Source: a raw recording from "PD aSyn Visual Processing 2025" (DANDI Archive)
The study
It concerns visual processing in mice in relation to alpha-synuclein, the protein that aggregates in Parkinson's disease. Primary visual cortex (V1) was imaged by two-photon microscopy. The files do not say which mice were disease models and which were controls.

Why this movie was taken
It is one of many recordings of V1 activity, not chosen for what it shows, and it may be uneventful. The mouse (listed as male) was probably viewing drifting gratings (label 'DG'), but no stimulus times are stored. The same recording is filed under mice 312 and 322, so the animal is uncertain; both labels say 1mpi, probably one month post-injection. Left panel: fluorescence of jRGECO1a, a calcium indicator that brightens when neurons fire, at fixed contrast. Right panel: dF/F against each pixel's 25th percentile in this clip, from -12.0% (black) to +82.9% (white), with extra smoothing; its fine grain is noise, and tissue movement can make small specks flicker. The clip is a 59.6 s excerpt (raw frames 768-1367 of 1500, 10 per second), averaged in fours to 0.4 s per frame, so faster changes are blurred. Rigid motion correction was applied; bleaching was not corrected. Scale is not recorded; the picture may be rotated or mirrored.

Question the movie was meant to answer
Which parts of this V1 field change in fluorescence during the clip, when, and how strongly?

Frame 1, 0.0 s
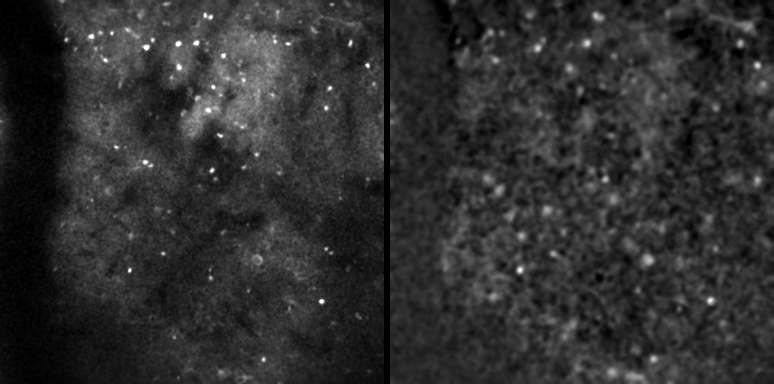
The tissue is a patch of mouse V1, where neurons expressing jRGECO1a sit among densely tangled dendrites and axons. When a neuron spikes, voltage-gated channels admit calcium, the indicator binds it and brightens, and the signal fades over roughly a second as calcium is pumped out. In mouse V1 generally, individual neurons prefer particular orientations and directions, and neighbours often differ, so drifting gratings tend to recruit scattered cells. The wider study asks whether alpha-synuclein alters such processing, but this clip has no stimulus times and no known disease status.

At the start, the population is mostly near its baseline, with sparse activity: a scattering of compact, roughly soma-sized spots stands above a grainy dF/F background, and some are probably neurons that fired just before or during this frame. The diffuse raw glow is probably mostly neuropil, and one cell shows the ring expected when indicator fills cytoplasm but not the nucleus. The many small, intense raw puncta are not necessarily active; jRGECO1a is known to accumulate in lysosomes, and many of these puncta lack a matching dF/F peak. The dark channels and the dark margin probably reflect blood vessels, which block light, or poor expression. One frame cannot separate brief firing from slow drift.

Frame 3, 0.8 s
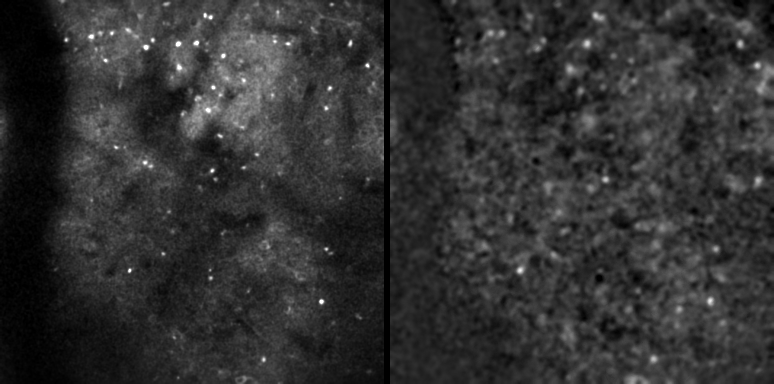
The sparse activity seen at the start dies down within a few hundred milliseconds, with no field-wide response replacing it. The ring-shaped neuron in the lower part of the field had one of the clearer dF/F peaks at 0.0 s; by 0.4 s that peak is nearly gone and the raw ring has faded too. This fits the tail of a calcium transient, with calcium being cleared and leaving jRGECO1a after spiking stopped; in mouse V1 this indicator's signal halves in about 0.4 s after a grating ends (PMC4846379). A focus shift is a poor alternative, because the bright raw puncta keep their sharpness while the ring fades. Several other soma-sized spots also weaken, one of them only after 0.4 s.

A patch near the lateral edge, opposite the dark margin, brightens at 0.4 s and partly subsides by 0.8 s, possibly from brief local neuropil or cell activity.

A few compact peaks stay nearly constant and coincide with raw puncta, so they are more likely indicator deposits than firing neurons; this narrows the earlier reading of compact spots as active cells.

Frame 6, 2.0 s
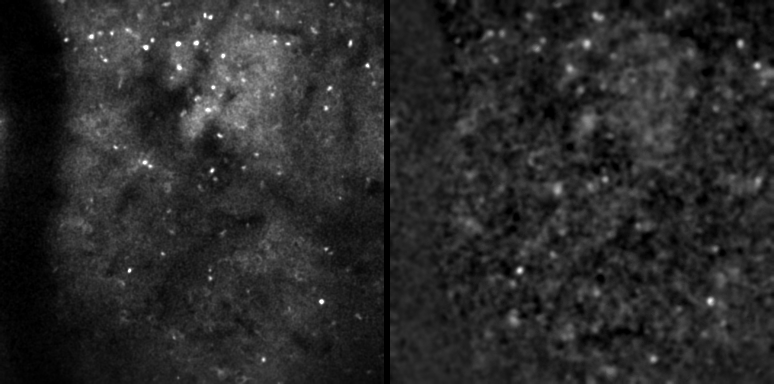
A brief, coordinated burst involves much of this V1 patch at once and is over by 2.0 s. At 1.2 s jRGECO1a brightens diffusely, by about 13 points of dF/F in the lower half and about 4 in the upper half, while several separate soma-sized spots light up within it. The diffuse part probably reports calcium in many dendrites and axons active together, and the spots probably report individual neurons firing. In the lower field near the margin, a soma that was inconspicuous at 0.8 s peaks at 1.2-1.6 s, then nearly vanishes; its immediate neighbour, a stable punctum, stays bright throughout, as expected of an indicator deposit.

The diffuse signal is already falling at 1.6 s and ends lower than at 0.8 s, while some somata outlast it, so firing or calcium clearance probably differs among cells. A grating or an arousal change could drive this. The unevenness argues against a simple laser fluctuation, and the puncta keep their contrast and position through the burst, so axial movement contributes little.

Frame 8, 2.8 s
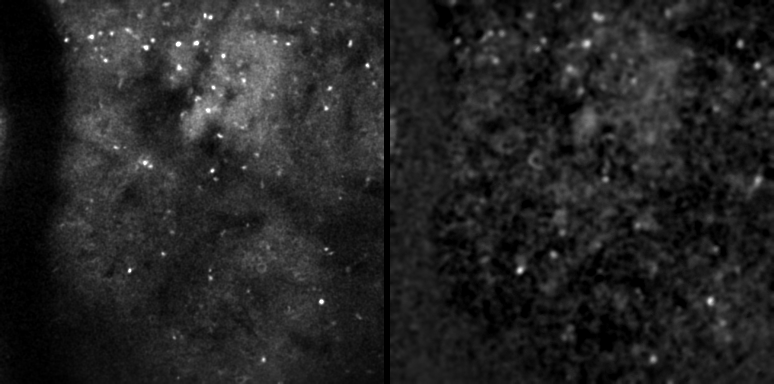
The coordinated burst does not return in force. Neuropil brightens weakly and diffusely at 2.4 s, by 3-4 points in both the lower and the upper field, then falls below its 2.0 s level by 2.8 s, as expected if many dendrites and axons share a small rise in calcium and then clear it. The rise is close to the frame-to-frame flicker, so it is only tentatively neural, but puncta stay sharp and in place, which makes a focus shift unlikely.

Single neurons end their transients at different times. Two soma-sized peaks in the lower half, still clear at 2.0 s, are nearly gone by 2.4 s, whereas another near the bottom strengthens at 2.4 s and weakens by 2.8 s. This supports staggered firing or clearance across cells.

In the upper field a compact patch beside the dark channel stays raised through 2.8 s, but it has held much the same level since 0.0 s, in and out of the burst, so it is a standing baseline difference rather than activity that outlasts the burst. A crescent-shaped cell rim also persists, probably indicator-filled cytoplasm around a nucleus.

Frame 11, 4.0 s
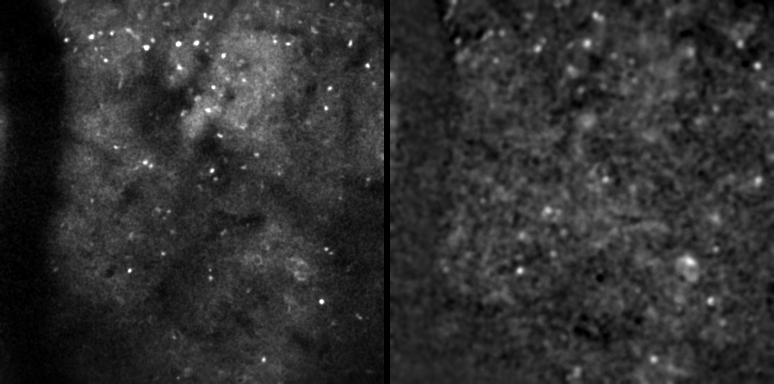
Small groups of neighbouring neurons in the lower field activate in succession while the surrounding neuropil slowly brightens. At 3.2 s the cell touching the earlier ring-shaped neuron is the brighter of that pair; at 3.6 s the ring-shaped neuron itself peaks, its raw cytoplasmic ring brightening too. By 4.0 s both are much dimmer, and another cluster about four soma widths away has lit up abruptly, with one strong ring and a weaker one touching it. Stable puncta nearby hold position, so these are separate cells rather than one displaced cell. Sequential spiking is the likeliest cause, perhaps from different tuning or inputs, but such a sequence does not show that one cell drives the next.

The diffuse jRGECO1a signal climbs by 3.6 s and is higher again at 4.0 s, more gradually than the earlier burst, which fits weak activity shared across many dendrites and axons. Puncta keep their contrast and position, so a focus shift contributes little. The crescent-shaped rim, persistent earlier, has now faded.

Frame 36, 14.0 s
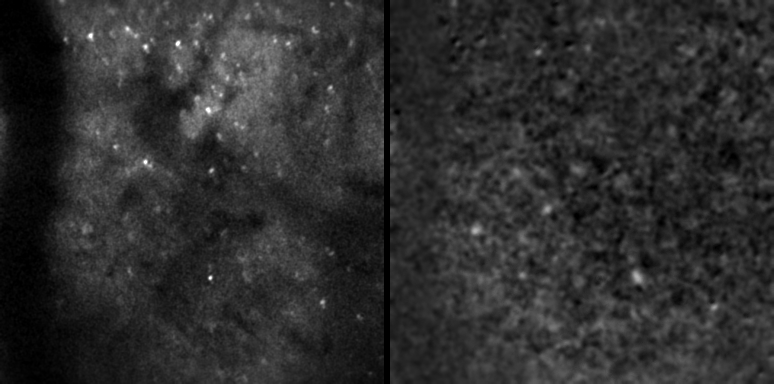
This V1 patch now fires in repeated population events about 4 s apart, peaking at 5.2, about 9.5 and 13.2 s, with a smaller one between at 11.6 s; by 14.0 s it is quietening again. At 5.2 s neuropil rises in both upper and lower field, and a few somata stay intense to 5.6 s. At 9.2-10.0 s a bottom-edge cell reaches the top of the dF/F scale. Such spacing, continuing from the burst at 1.2 s, suggests a repeating drive such as a grating, though no stimulus times can confirm it.

A soma near the dark margin, inconspicuous at 4.0 s, brightens sharply at 11.6 s with several lower-field cells, one with a tapering extension that is probably a proximal dendrite. It fades by 12.4 s, then is bright again from 12.8 s, joined at 13.2 s by a second soma deeper in the field. This repetition supports renewed spiking followed by calcium clearance rather than indicator accumulation.

The imaged depth probably starts to change here: puncta, presumed inert, hold steady to 9.6 s, lose about a fifth of their contrast by 11.2 s and dim to about half at 14.0 s. The collapse at 14.0 s is therefore partly movement; the fall at 12.4 s, with puncta little changed, is more convincing.

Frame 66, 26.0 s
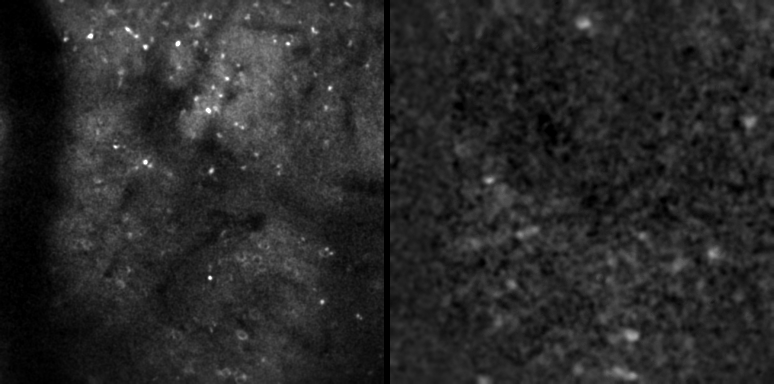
The V1 population alternates between near-silence and shared bursts that keep the 4 s spacing, at 17.2 s, more weakly at 21.2 s, and at 25.2-25.6 s; by 26.0 s it is falling out of the last. Some neurons rejoin from burst to burst: a lower-field soma near the margin that fired at 1.2-1.6 s is active again at 17.2-17.6 and 25.2-25.6 s, and the cell with the tapering process takes part at 17.2 and 25.2 s. Such recurrence suggests a repeated input reaching a partly stable set of cells.

From 22.0 to 24.8 s only isolated cells signal: a soma beside the dark margin is bright at 22.0 s and gone by 22.4 s, and a lower-field cell appears at 24.0 s and fades within 0.8 s. At 25.2-25.6 s jRGECO1a brightens across the neuropil, most strongly in the lower field. The diffuse signal collapses within 0.4 s, but a cell near the bottom with a raw cytoplasmic ring and a crescent-shaped upper-field cell outlast it, probably through more spikes or slower clearance.

Puncta are sharper than at 14.0 s and were steady through the decline after 17.2 s, which is convincing calcium decay. They begin dimming again from 25.6 s, so the last collapse may include some movement.

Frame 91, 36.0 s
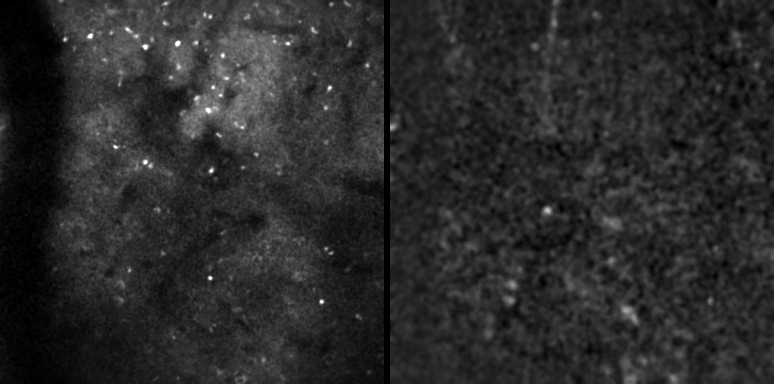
The V1 patch goes through further shared bursts on the 4 s beat, at 29.2-29.6 and 33.2 s, with a smaller lower-field rise at 26.8 s between beats. The margin soma that fired at 11.6-13.6 s reaches the top of the dF/F scale again at 26.4-26.8 s, and the deeper soma that joined it then returns at 29.2-29.6 s with a bottom-field cell, so the bursts reuse some cells.

Two adjacent neurons overlap and then separate in the burst at 33.2 s. From near-silence at 32.0 s, a lower-field soma near the dark margin peaks at 32.8 s; both are bright at 33.2 s as neuropil peaks, and by 33.6 s the first has dimmed while its neighbour still holds. The diffuse signal collapses by 34.0 s and the patch is quiet at 34.4 s. Puncta change little meanwhile, so staggered spiking is the likeliest reading.

Depth does shift in this interval: early puncta are weakest near 26.4-27.6 s and partly recover from about 31 s, so the rings lost between 26.0 and 36.0 s may simply have left focus. At 36.0 s the pair is weakly raised with an elongated lower-field cell. The small mid-field spot is not new: it also flashed at 4.0 and 8.8 s, when focus was steady, so it is probably a small active cell or process.

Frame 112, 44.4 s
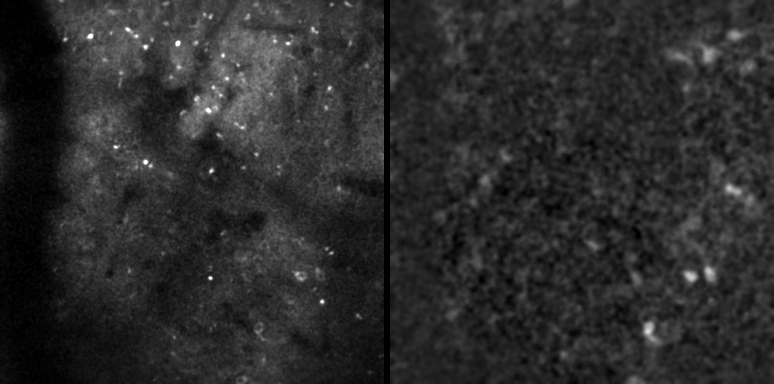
Some of the strongest single-cell responses in the movie occur around another shared burst. After a burst at 37.2 s across both upper and lower field, one lower-field soma, on the side away from the dark margin, jumps to the top of the dF/F scale by 39.6 s and stays there to 40.8 s. A close neighbour is equally bright at 39.6 s, drops by 40.0 s and returns at 40.8 s as the neuropil rises again, so the two receive overlapping but not identical drive. The margin soma and a bottom-edge cell reached the same ceiling earlier, so these responses are not unique.

The onset needs care: puncta fade to about half by 39.6 s, when many upper-field structures near the margin also flash, so a depth change adds to that frame. The two cells' later behaviour, while puncta recover, is better evidence of spiking.

The neighbour fades by 41.6 s, while a bottom-edge cell peaks at 41.2-41.6 s. The diffuse signal drops below baseline by 42.0 s with puncta steady, so focus is a poor explanation. The first soma fades through 42.4 s, as expected of calcium clearance, brightens again from 43.2 s to 44.0 s, and is dimmer at 44.4 s, when a different adjacent cell has appeared. A lower-field cell and scattered far-upper structures are active too, suggesting that successive events recruit changing subsets.

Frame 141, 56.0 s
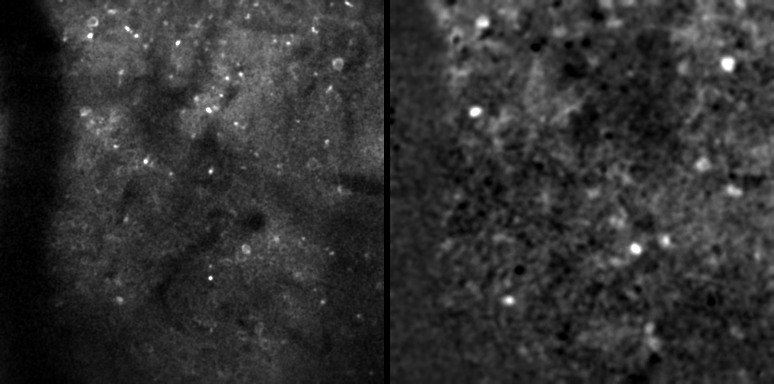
Much of this V1 patch is probably being viewed at a shifted depth by 56.0 s, but rhythmic activity continues through the change. Shared bursts recur at 44.8, about 49.6 and 52.8 s; that at 44.8 s brings sharp responses in several lateral and lower-field cells. The dominant lower-field neuron signals almost continuously from 47.2 to 51.2 s, with a dip at 49.6 s when another lower-field soma reaches the scale top. A bottom-field neuron stays intense from 52.8 to 54.0 s, outlasting the neuropil peak, then fades by 54.4 s.

Puncta lose contrast from 48.8 s and stay near 40-50% of their starting level, leaving dark holes in dF/F. Inert deposits should not switch off with spiking, so axial brain movement, perhaps from body movement, is the likelier cause. Several rounded cells with raw cytoplasmic rings now occupy places that were inconspicuous at 44.4 s, and coming into view is part of why they appear.

Their blinking is less easily explained that way. A cell in the far upper field is strong at 54.4 s, nearly gone at 55.2 s and back by 55.6 s, while puncta contrast barely changes. Probably the new plane reveals these neurons and spiking sets much of their timing, though smaller movements cannot be excluded.

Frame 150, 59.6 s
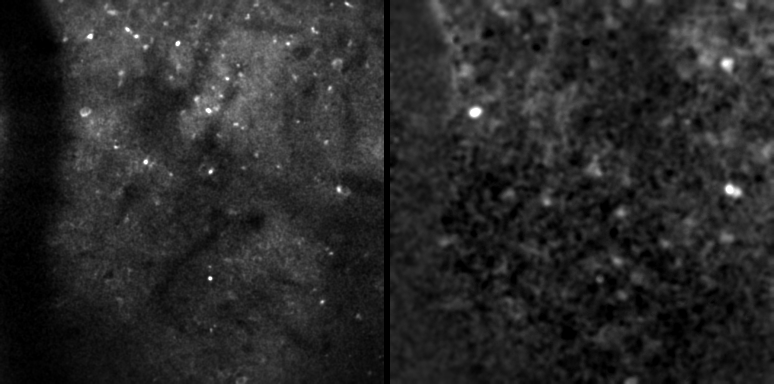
The lower V1 field has one more brief population event and then falls silent, while a few cells outside it become active. By 56.8 s several of the bright somata seen at 56.0 s are weak or gone. At 57.2 s, again on the 4 s beat, the lower neuropil brightens together with a soma near the dark margin and another deeper in the field, both with raw cytoplasmic rings. The diffuse signal is already falling at 57.6 s, and the margin soma outlasts it. By 58.4 s both somata are lost and the lower neuropil sits below baseline, as expected of spiking followed by calcium clearance.

At 58.4 s two upper-field cells bright at 56.0 s return at the same places, together with a cell at the lateral edge that was bright at 56.4-56.8 s and dim from 57.2 to 58.0 s. All three remain strong at 59.6 s, though the cell near the margin dips at 58.8 s. Puncta and the fine structure of the field show no matching jump as these cells vanish and return, so renewed, sustained firing is at least as likely as a depth change. A small movement affecting only thin cytoplasmic rings remains possible.

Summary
In V1, spikes admit calcium, jRGECO1a brightens, and the signal fades as calcium is cleared. Here neurons in the patch are mostly quiet but are drawn, about every 4.0 s, into brief shared events in which neuropil brightens for about 0.4-1.2 s alongside scattered somata. Fifteen fall near 1.2, 5.2, 9.5, 13.2, 17.2, 21.2, 25.4, 29.4, 33.2, 37.2, 41, 44.8, 49.6, 52.8 and 57.2 s, with smaller ones between, as at 11.6 and 26.8 s. Participating cells vary, although some recur, and some outlast the neuropil. One lower-field neuron is prominent from about 39 to 51 s in several strong episodes, after weaker ones near 15, 21 and 33 s.

Apparent depth changes complicate this. Presumed inert puncta are steady to 9.6 s, lose about a fifth of their contrast by 11.2 s, dip further at 14.0, 26.4 and 39.6 s, and stay near 40-50% after about 49 s, when new ringed somata appear. The shared events are not explained this way, because puncta contrast hardly follows the 4 s cycle. A repeating visual stimulus probably drives them; its timing is not stored, and any effect of alpha-synuclein remains unknown.

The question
The movie answers this well for where and when, less well for cause. Neuropil changes most consistently: in most shared events it rises about 5-15 points of dF/F in the lower field, and usually less in the upper field. The strongest clear single-cell responses reach the display ceiling of 82.9% dF/F, so their true peaks are unknown: a bottom-edge cell at 9.2-10.0 s, a soma near the dark margin at 11.6, 12.8-13.2 and 26.4 s, and a lower-field pair at 39.6-40.8 s, one of which stays at the ceiling throughout. In the less smoothed fluorescence the largest rises are roughly 150%. Upper-field cells are sparser until late, with bright ones from about 51 s to 59.6 s. The late cells probably came into view with the depth shift, but much of their blinking is not matched by puncta. Changes near 14.0 and 39.6 s cannot be cleanly separated from axial movement. Grating tuning cannot be read without stimulus times.

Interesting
First, the shared events are strongly periodic: the neuropil autocorrelation is about 0.4-0.6 at 4, 8 and 12 s. A second grating-labelled recording shows the same 4.0 s period, whereas one labelled both spontaneous and gratings does not. This suggests that neurons follow a repeating grating; a slow internal rhythm is less likely, and periodic movement less likely still. I am confident of the rhythm and fairly confident of its cause, although the two grating recordings may share an animal. Alignment to stimulus and movement logs over all 1500 frames would test it.

Second, the prominent lower-field neuron signals in episodes of up to about 4 s, strongly only from 39 to 51 s. It peaks near 40, 44.0 and 48.4 s, again about 4 s apart. It might prefer certain gratings, have entered a more excitable state, or sit better in focus then. Spiking is likely; the reason for its timing is uncertain. Repeated gratings with a stable co-expressed marker and depth tracking would help.

Third, some somata outlast the neuropil signal, as at 1.2-1.6 and 33.2-33.6 s, when puncta were fairly steady. Longer firing or slower calcium clearance could explain this, with moderate confidence. Faster imaging with simultaneous cell-attached recording would distinguish them.

